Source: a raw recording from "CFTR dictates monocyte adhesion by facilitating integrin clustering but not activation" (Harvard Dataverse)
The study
The authors study how the CFTR channel, mutated in cystic fibrosis, affects monocyte adhesion and integrins. Monocytes were recorded in flow chambers on three experiment days, with or without the chemokine CCL2 and with 0, 10 or 50 µM CFTR inhibitor.

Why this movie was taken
It is one of many fields in the collection, made to compare these conditions; it was not selected for what it shows. Here CCL2 is present and cells were treated with 10 µM inhibitor (compound and timing not recorded). Nothing is recorded as added during the movie. The paper describes a chamber coated with P-selectin and ICAM-1. Monocyte source is not recorded for this assay. Single panel, transmitted light with DIC-like relief; no fluorescence, and integrins are not labelled. Dark bands at top and bottom appear to be channel walls. Flow runs right to left (inferred). About 0.97 µm per pixel (inferred); 30 raw frames, 0.1 s apart (inferred), 0 to 2.9 s, without registration or shading correction. Shear stress and time since flow began are unknown. 'Adherence' names the assay, not each cell's behaviour. Cell density differs between fields, and the movie is very short.

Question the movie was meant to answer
Under flow, with CCL2 and 10 µM CFTR inhibitor, which monocytes move, which stay in place, and does this change during the recording?

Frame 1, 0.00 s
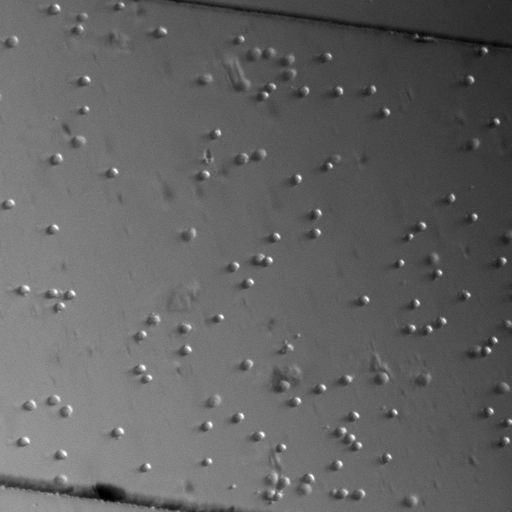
Monocytes in this chamber are being tested on the step by which they leave blood: catching a vessel wall under flow and stopping there. In work on leukocytes generally, PSGL-1 on the cell forms brief, force-bearing bonds with P-selectin, which slow the cell into rolling. CCL2 then signals through CCR2, and Rap1, talin and kindlin switch β2 integrins such as LFA-1 to a high-affinity form, which also gathers into clusters that grip ICAM-1 and arrest the cell. Monocytes lacking CFTR are reported to activate their integrins normally but fail to cluster them, and so adhere poorly (PMC13685610). An inhibitor might therefore leave cells rolling or detaching where they should stop; 10 µM may block CFTR only partly.

At this moment roughly a hundred cells lie between the channel walls, mostly round and compact with little sign of spreading, which fits rolling, recent arrest or simple settling. A few have irregular outlines, possibly from protrusions or damage. Most are sharply focused and so probably share one plane near the surface, while softer ones may sit at another depth or be flatter. Several form pairs or short chains, which could reflect capture of one cell by another or just chance crowding. One frame cannot separate rolling from firm adhesion, and integrin state is not labelled; displacement over the next frames will be the test.

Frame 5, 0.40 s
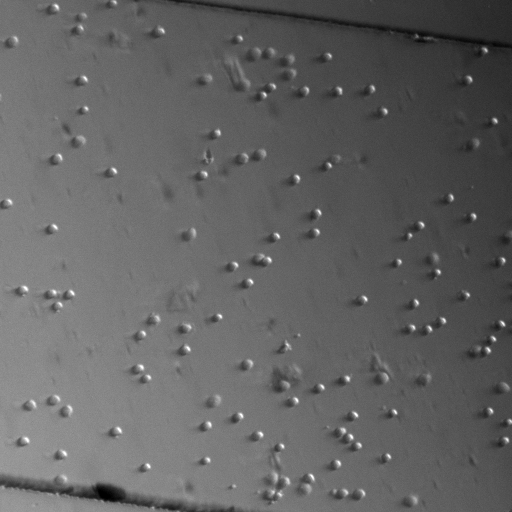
Monocytes in the same flow are behaving in two ways: many creep downstream while others stay put. Most sharply focused, round cells advance only about a tenth of their diameter in 0.4 s, and most of the faster ones no more than about a quarter, while neighbours and surface marks hold still, so this is not stage drift. Such slow travel suggests rolling, probably with P-selectin bonds forming at the front and breaking at the rear. Drift along the wall in weak flow is possible too, since shear is unknown and smooth cells hide rotation. One irregular cell changes outline slightly as it advances, as if turning over.

Two cells go much faster, each covering about two-thirds of a diameter, and may hold fewer bonds. One, near the upper wall, moves through the whole interval. The other, at the upstream edge, makes most of its advance within 0.2 s, sharpens and then slows to a creep, as if more bonds had taken the load. Most softly focused cells stay in place, so they are probably attached, either flattened or on another surface, rather than floating. Some sharp cells also hold still, consistent with integrin–ICAM-1 arrest, but 0.4 s cannot exclude a pause. Without a control field, none of this can be assigned to the inhibitor.

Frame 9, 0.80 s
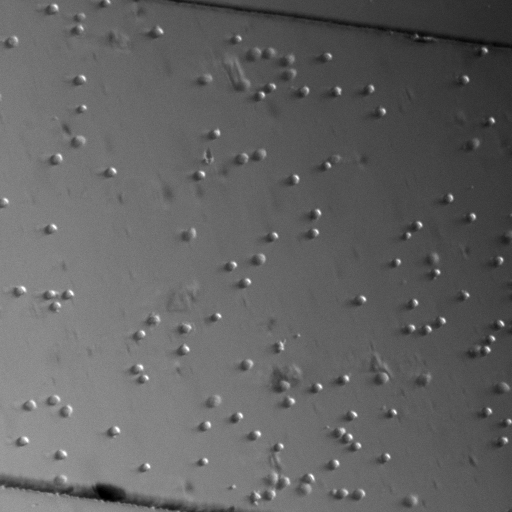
A monocyte near mid-field loses its hold and is swept away, while most other movers keep creeping. The sharp cell, touching a softly focused one, turns faint at 0.6 s as a thin streak grows downstream from its position. By 0.7 s the cell is gone and the streak lies nearer the outlet, while the soft partner stays. This is a release into flow, not concealment behind the partner. The freed cell travels close to 200 µm in 0.1 s. A similar streak crosses beside the upper wall at 0.5 to 0.6 s and is probably a cell passing without being caught. Flow is therefore strong, so creepers moving only about a tenth of a diameter in 0.4 s must be restrained, most likely by bonds, rather than drifting freely.

Near the lower wall, an irregular cell lets go on the upstream side of a held neighbour, blurs at 0.6 s as it passes, and is sharp and stationary again by 0.7 s just downstream of it. It covers about two diameters, so lost grip does not always end in release. The cell near the upper wall slips a further two-thirds of a diameter. The irregular mid-field cell shifts and changes outline, supporting rotation. Elsewhere, a small cell creeps away from a stationary soft neighbour, so at least some close pairs are not firmly joined. The held cells show no spreading.

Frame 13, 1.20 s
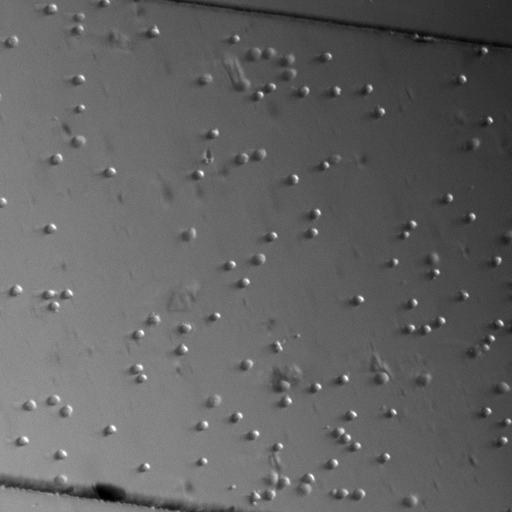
A second monocyte is being pulled off at the end of this interval, while the rest still divide into creepers and holders. It is a sharp cell in the cluster near the upstream edge, resting against a soft neighbour. At 1.2 s it turns faint and a short streak reaches downstream from it, so its bonds are failing and flow is carrying it off. Another streak crosses the field from the upstream edge between 0.8 and 1.0 s, at over 300 µm in 0.1 s, probably a cell farther from the surface that is not captured.

Most movers again advance only about a tenth of a diameter in 0.4 s. The fastest creeper I can follow, toward the upstream side, covers about half a diameter and closes on a smaller cell just ahead of it. Two such close cells travelling at different speeds points to differing drag or bond number, since flow alone should carry similar neighbours alike. The cells that slipped near both walls have now almost stopped, so that fast travel was intermittent, as when clusters of selectin bonds fail and re-form.

The irregular mid-field cell advances and changes outline again, and the small cell keeps leaving its stationary soft neighbour. Several sharp cells have not visibly moved, which makes firm adhesion somewhat likelier than a brief pause, though it does not show integrin activation.

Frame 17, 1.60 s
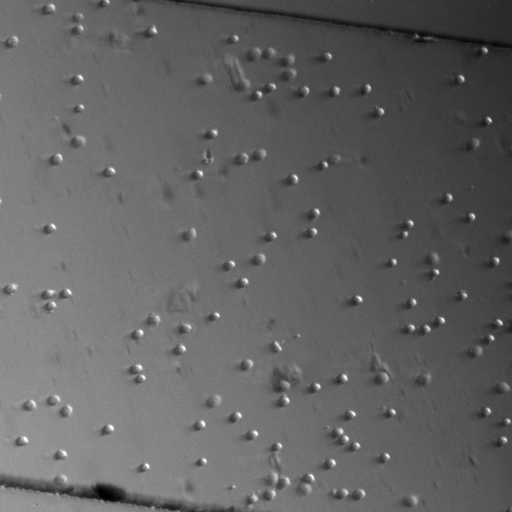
The monocyte at the upstream edge that had begun to come loose is swept away at once: by 1.3 s only its soft neighbour remains. The streak that began at the cell lies across mid-field at 1.3 s and close to the outlet side by 1.4 s, so this was a release into flow. The freed cell travels about 200 µm in 0.1 s, roughly 2 mm/s if the inferred scale and timing are right. Creepers move a few micrometres per second, nearly a thousand times slower, so bonds are probably holding them back. A further streak crosses from the upstream edge at 1.4 to 1.5 s, probably another cell passing uncaptured.

Near the downstream edge, another cell slips almost half a diameter, mostly in the first 0.2 s, changes outline, then nearly stops. Near the lower wall, the irregular cell that had been holding slips by about two-fifths of a diameter from 1.4 s and softens as it goes. In both, a few bonds may have failed while others kept the cell on the surface; brief slowing is not proof of arrest. Other movers typically creep about a tenth of a diameter, and several sharp cells remain held.

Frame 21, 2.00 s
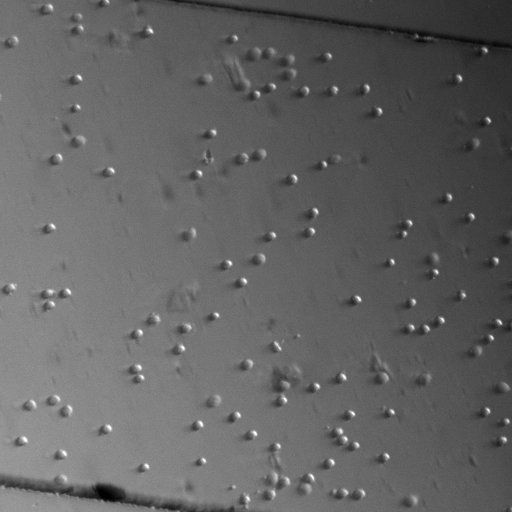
Near the lower channel wall, the irregular monocyte keeps slipping, moving about two-thirds of a diameter downstream while the held cell it earlier passed stays put. Its advance is jerky: it slows between 1.7 and 1.9 s and jumps again by 2.0 s. This is the same cell that surged before, so repeated bond loss fits something about that cell, perhaps few working bonds or an outline that catches the flow. The cell remains near the surface and regains sharp focus after its blur, so it has slipped without being released.

Elsewhere, creepers typically advance about a tenth of a diameter. In a close trio toward the downstream side, all three cells creep but at unequal rates, the fastest covering about a tenth of a diameter and the slowest almost nothing. Because such near neighbours should feel similar flow, the difference more likely lies in each cell's bonds or the ligand beneath it.

No cell detaches within the field and no further free-flowing cell crosses it, so the two earlier losses look like isolated events. Several sharp cells have held for 2 s, favouring firm adhesion over a brief pause, but no cell visibly spreads, and no shift from creeping to arrest is evident.

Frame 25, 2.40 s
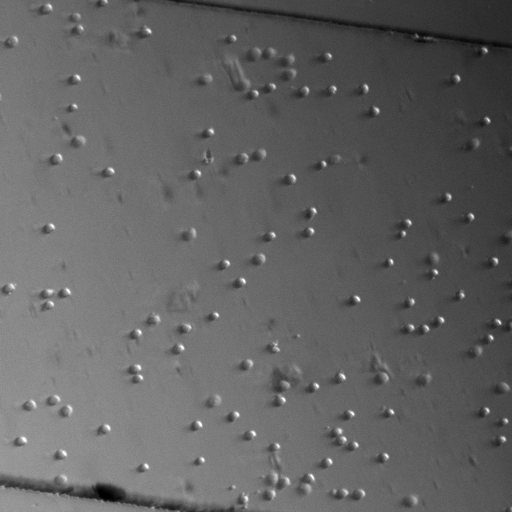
Most moving monocytes are creeping slowly, and the cell that had been slipping near the lower wall has almost stopped, while the held cells keep their places. Creepers typically advance about a tenth of a diameter in 0.4 s, and the clearest movers about a quarter, in small steps. That is roughly 2 µm/s for a typical creeper and 7 µm/s for the fastest, if the inferred scale and timing are right. Bonds probably form downstream as others break behind; in leukocyte-like HL-60 cells, ICAM-1 beside P-selectin slows rolling (PMC10164934), so partly engaged integrins could add to the drag here. No long slip recurs near the walls, so the fast episodes remain intermittent.

The irregular mid-field cell again changes outline as it advances, from elongated to knobbly. That supports tumbling along the surface, though deformation is possible. The small cell beside a soft, stationary neighbour in mid-field now barely advances. Its bonds may be holding longer, but such a brief pause does not show integrin arrest.

No cell clearly detaches or spreads. After 2.4 s, creepers and holders look like states that mostly outlast this recording, and the inhibitor's contribution remains unknown.

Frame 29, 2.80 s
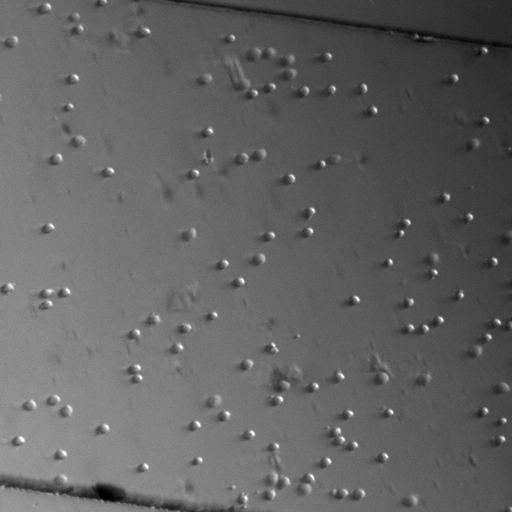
A single monocyte on the lower-wall side of the channel briefly loses its grip and then slows again, while the rest of the population keeps its split between creeping and holding. This cell barely moves for 0.1 s, then slips most of a diameter in all, chiefly between 2.6 and 2.7 s. It looks softer just before the jump, perhaps because it tilted or lifted as bonds failed. It is sharp again afterwards and slower, so new or remaining bonds probably took the load, though this is no proof of integrin arrest. It lies several cell diameters from the wall and is round, so such slips are not confined to the wall or to irregular cells.

The irregular mid-field cell again changes outline while creeping, consistent with tumbling. Other movers mostly keep their small steps, and many sharp and soft cells stay fixed. No cell clearly detaches or spreads, so no shift toward arrest is visible within 2.8 s. CCL2 was present throughout and may have acted on the held cells before recording began; the inhibitor's effect cannot be judged without control fields.

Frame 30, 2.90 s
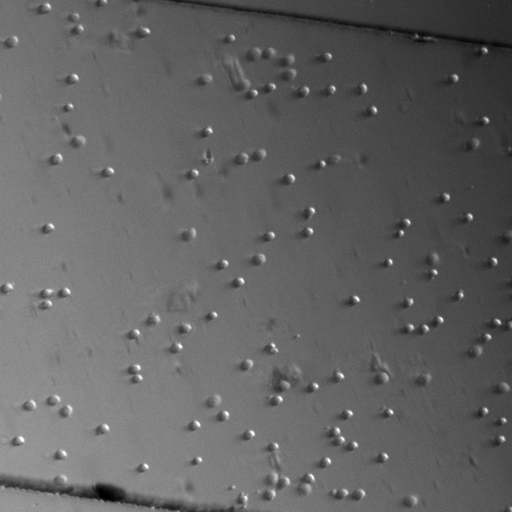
The monocytes end the recording as they began, divided between slow creepers and cells that hold their place. In this last 0.1 s, several sharp, round cells move downstream by no more than about a tenth of a diameter, including some toward the lower wall and mid-field. That matches their earlier pace and fits rolling, with bonds probably turning over quickly enough to keep each cell moving but on the surface. Many soft cells and several sharp ones do not measurably move. The irregular mid-field cell barely changes outline, so its tumbling is too slow to show in this interval.

No cell slips far, detaches or spreads. Over 2.9 s, then, the movie shows persistent creeping and holding, occasional slips and two releases, with no visible shift toward arrest in the presence of CCL2. Integrin arrest of the holders remains an inference, and whether partial CFTR block keeps the creepers rolling needs the untreated and no-CCL2 fields.

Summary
Monocytes leave blood by first catching a vessel wall on brief P-selectin bonds, then arresting when chemokine signals such as CCL2 make their integrins grip ICAM-1. CFTR is reported to support integrin clustering, not activation (PMC13685610), hence the inhibitor. From 0 to 2.9 s, the cells kept to two behaviours. Most sharply focused, round cells crept downstream, typically covering about two-thirds of a diameter (2 to 3 µm/s), and the fastest steady creepers about one and a half. Nearly all softly focused cells and a minority of sharp ones held their places. Creeping was interrupted by slips: near the upper wall before 0.8 s, near the lower wall, where one irregular cell passed a held neighbour at about 0.6 s and slipped again from 1.4 to 2.0 s, near the downstream edge at 1.2 to 1.4 s, and in another cell between 2.6 and 2.7 s. Two sharp cells were released, at mid-field at 0.6 s and near the upstream edge at 1.2 s; each left a streak starting at its own position, at roughly 2 mm/s. Three other streaks before 1.6 s were probably free cells passing uncaptured. No cell visibly spread.

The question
The movie answers this partly. About six in seven sharp cells move, at unequal speeds; comparing 0.00, 0.80, 1.60, 2.40 and 2.90 s shows them gaining ground while surface marks stay fixed. Nearly all soft cells and the remaining sharp ones stay in place. Individual cells slip, slow or are released, but the typical creeping speed stays steady and the population shows no clear shift toward arrest or release. Free cells travel nearly a thousand times faster, so the creepers are restrained, probably by selectin bonds. Rolling and integrin arrest are inferred, because neither rotation of smooth cells nor integrin state is visible. In other fields of the same day, about nine in ten cells crept without CCL2 (two fields) and about one in five with CCL2 alone (one field). With CCL2 and 10 µM inhibitor, a little over half crept here and in one sister field, but about one in six in another. This fits CCL2 favouring arrest and the inhibitor partly undoing it, but sister fields differ as much as the conditions do, so it is not established.

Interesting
1. Both released cells lay against a stationary soft cell that stayed. Contact may lift a creeping cell off its bonds or into faster flow. The releases are clear, the role of contact is low confidence, with two events. The irregular cell passing its neighbour near the lower wall stopped again, so contact does not always end in release. Test: count releases with and without contact in longer, faster recordings.

2. Several cells slip, then creep slowly again; one near the upper wall covers over a diameter by 0.8 s, then only about a third of one by 2.9 s. Bond clusters may fail while new bonds or stretched tethers take the load. The slowing is clear, its cause uncertain. Test: high-speed tracking with PSGL-1 or P-selectin blockade.

3. Nearly all soft cells hold, whereas most sharp neighbours creep. Many soft cells look broader, so they could be flattened, firmly adherent cells, or cells on another surface. The association is fairly sure, the cause unknown. Test: focal stacks, then β2-integrin blockade or EDTA, which also disrupts selectin bonds, so the blockade is more specific.

